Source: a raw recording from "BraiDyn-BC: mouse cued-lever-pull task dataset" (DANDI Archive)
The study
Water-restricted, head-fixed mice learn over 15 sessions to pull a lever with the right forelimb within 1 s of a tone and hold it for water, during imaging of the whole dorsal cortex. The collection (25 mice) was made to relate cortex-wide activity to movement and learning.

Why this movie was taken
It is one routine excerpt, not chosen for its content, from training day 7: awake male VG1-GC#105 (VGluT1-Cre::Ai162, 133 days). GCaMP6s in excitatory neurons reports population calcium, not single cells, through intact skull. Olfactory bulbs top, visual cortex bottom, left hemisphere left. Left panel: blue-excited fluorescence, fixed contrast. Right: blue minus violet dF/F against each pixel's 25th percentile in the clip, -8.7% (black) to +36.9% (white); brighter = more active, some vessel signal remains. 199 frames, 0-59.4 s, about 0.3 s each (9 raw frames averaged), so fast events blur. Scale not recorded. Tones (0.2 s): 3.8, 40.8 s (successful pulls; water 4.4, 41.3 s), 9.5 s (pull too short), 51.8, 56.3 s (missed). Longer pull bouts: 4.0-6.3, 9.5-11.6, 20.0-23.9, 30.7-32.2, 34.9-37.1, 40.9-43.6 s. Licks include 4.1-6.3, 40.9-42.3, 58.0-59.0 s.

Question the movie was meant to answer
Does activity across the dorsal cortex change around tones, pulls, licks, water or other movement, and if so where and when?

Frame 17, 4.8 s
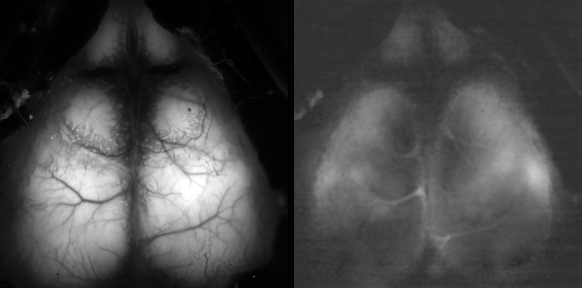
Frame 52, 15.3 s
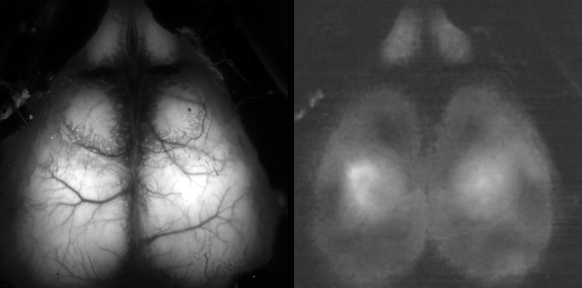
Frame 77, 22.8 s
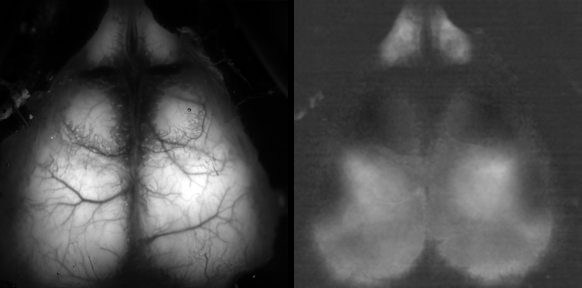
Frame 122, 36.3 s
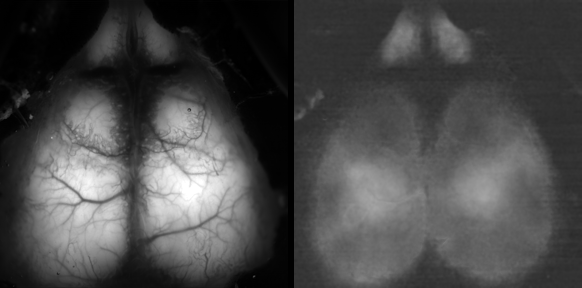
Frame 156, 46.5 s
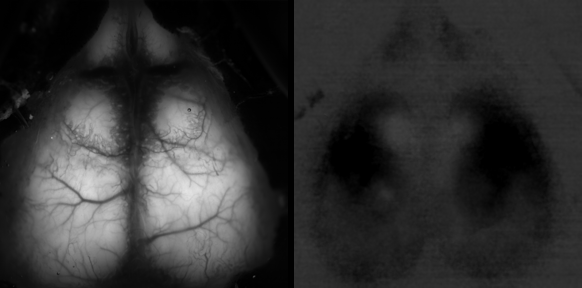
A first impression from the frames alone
Large veins brighten briefly near pull onset but look dark during the strongest pull-free surge. Seen: the same venous tree stands out bright at 4.8, 9.9, 20.1, 35.4 and 47.4 s, all within about 0.8 s of a pull onset, and at 42.3 s within a pull. At 20.1 s it is bright in the frame just after the 20.0 s onset. From 49.2 to 57.6 s the same vessels are dark lines, although cortical activity reaches its maximum at 55.8-57.6 s. Known: functional hyperaemia usually takes about a second or more, and venous changes tend to come late. Inference: a simple blood response to local firing does not explain this timing or the lack of venous brightening in the largest surge. Straining or bracing during the pull could change intrathoracic and venous pressure and briefly alter sinus blood volume or oxygenation. Small brain displacement or mismatch between blue and violet correction could also do it.

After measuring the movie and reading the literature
Brain-surface veins briefly pale as mouse moves
In this one-minute clip, two large veins near the midline of the mouse's brain looked paler in all eight bouts of lever pulling with licking, as if they briefly held less blood, a vein response already described at the onset of running.

The reader's bright veins can be seen in the corrected panel, but there the effect is not consistent: averaged over all 11 pull bouts, none of four vein regions beats chance. The firm result lies in the violet, calcium-insensitive signal, rebuilt from the two panels.

In violet, the left parietal and right posterior veins brighten against adjacent cortex in 9 of 11 pull bouts, and in 8 of 8 that include licking. The left vein's rise is half complete within 0.8 s of bout start and its peak comes 1.2-2.1 s before the tissue reaches its violet minimum, the expected later hyperaemia, in 8 of 8. The sinus itself changes little. Anterior veins change much less; a fixed dark spot and rostral vessels do not change.

Could processing have made it? Smoothing applied to only one panel inflated it by about 10%, and an error in camera offset alters it slightly; with both allowed for it stays. In the blue image alone the vein also becomes shallower and narrower, one signal rather than two. In-plane shift is not pull-locked. Local axial brain motion, or an oxygenation change, cannot be excluded. The dim junction may be affected by damping.

The best reading is a brief loss of blood from draining veins when a vigorous bout starts. That volume is lost is inferred; why is untested, because there is no pressure or breathing record. Against it, surrounding tissue also brightens somewhat in violet at onset, and the effect repeats in only 2 of 5 other movies, in one vein each, both in other mice; the same mouse at rest and another task mouse do not show it at pulls, and one movie has too few pulls.

The idea of straining during the pull is not supported as pull-specific: pull bouts without licking show it in 1 of 3, two vigorous no-lick bouts in the same mouse at rest do, and load tracks it in 3 of 6 movies. Pull, lick and effort remain confounded. Nor do late dark veins show a missing response to the great surge: vein and tissue blood volume rose after the 47-48 s bout and stayed up, and violet vein contrast does not change with the surge.

The biology is published: draining veins lose haemoglobin early at locomotion onset and dural vessels constrict in running. The dataset paper, in passages searched, does not describe it. What is left is the setting, and a caution about corrected signals near these veins.

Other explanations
1. In-plane displacement: tested, unlikely (3%). Vertical shift is not pull-locked (p 0.58) and does not follow vein width (r -0.13); 0.05 px predicts an antisymmetric change of at most 1%, observed +6 to +7.5% centred on the vein at hand-picked frames.
2. Axial motion or defocus: a fixed dark spot and rostral vessels do not change, against global blur; local brain movement under the skull is not excluded (10%).
3. Oxygenation change without volume change: not separable with two wavelengths (10%). The narrowing is not an independent test.
4. Processing: smoothing mismatch inflates the size by about 10% but the result stays; dim-pixel damping may inflate violet contrast at the dark junction and sinus, not tested. A ratio in place of the difference gives nearly the same corrected contrast.
5. Calcium signal or a 405 nm calcium response leaking into veins: cannot easily give more violet in veins than flanks, but may contribute (7%).
6. Pull-specific straining (the reader's idea): not supported as stated. 3 no-lick pull bouts: 1/3. One lick-only bout here: +0.5 and +0.1. In 823 four lick-only bouts: one clear (+3.0), p 0.16 overall. In 673 two of four no-lick bout starts are strong (+4.1, +3.2) by peak, p 0.004, though all 8 pulls give p 0.82. Load correlates with vein contrast in 3 of 6 movies (rho 0.58, 0.49, 0.55) and not in 3 (-0.12, 0.06, -0.18). Pull, lick and effort remain confounded.

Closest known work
PMC11931294 (opened), nearest: Eyre 2025. In 40 awake head-fixed mice, 2343 locomotion events, veins draining to the sagittal sinus show a fast early fall in total haemoglobin and constrict (one example session), before the barrel-cortex rise. Same: vein class, sign, order. Differs: running, absorption spectroscopy through a thinned window. Left as new: only the setting (lever pull with licking, GCaMP violet channel, intact skull).
PMC4181491 (opened): Gao & Drew abstract; 29 dural vessels constrict in locomotion while pial vessels dilate. Differs: two-photon, running.
PMC12119086 (opened, passages): GFP fluorescence rises at locomotion onset, linked to vessel constriction. Differs: two-photon neurons, not draining veins.
PMC12307678 (opened): the dataset paper.

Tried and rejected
Sub-pixel motion. Smoothing mismatch and offset error. Ratio in place of difference. Pull specificity. Surge-evoked vein darkening in violet: none with matched smoothing; -0.55 right vein without. Pull-locked corrected contrast: not significant in any of four vein regions. My first tally of repeats, 4 of 5 movies, came from looser tests and is withdrawn; vein by vein it is 2 of 5. Selectivity and width at hand-picked frames were replaced by bout-aligned tests. Averaging 0.3 s per frame cannot place the vein before or after movement within 0.3 s, and the 59 s excerpt and 25th-percentile baseline set the zero level but not a rise within one bout.

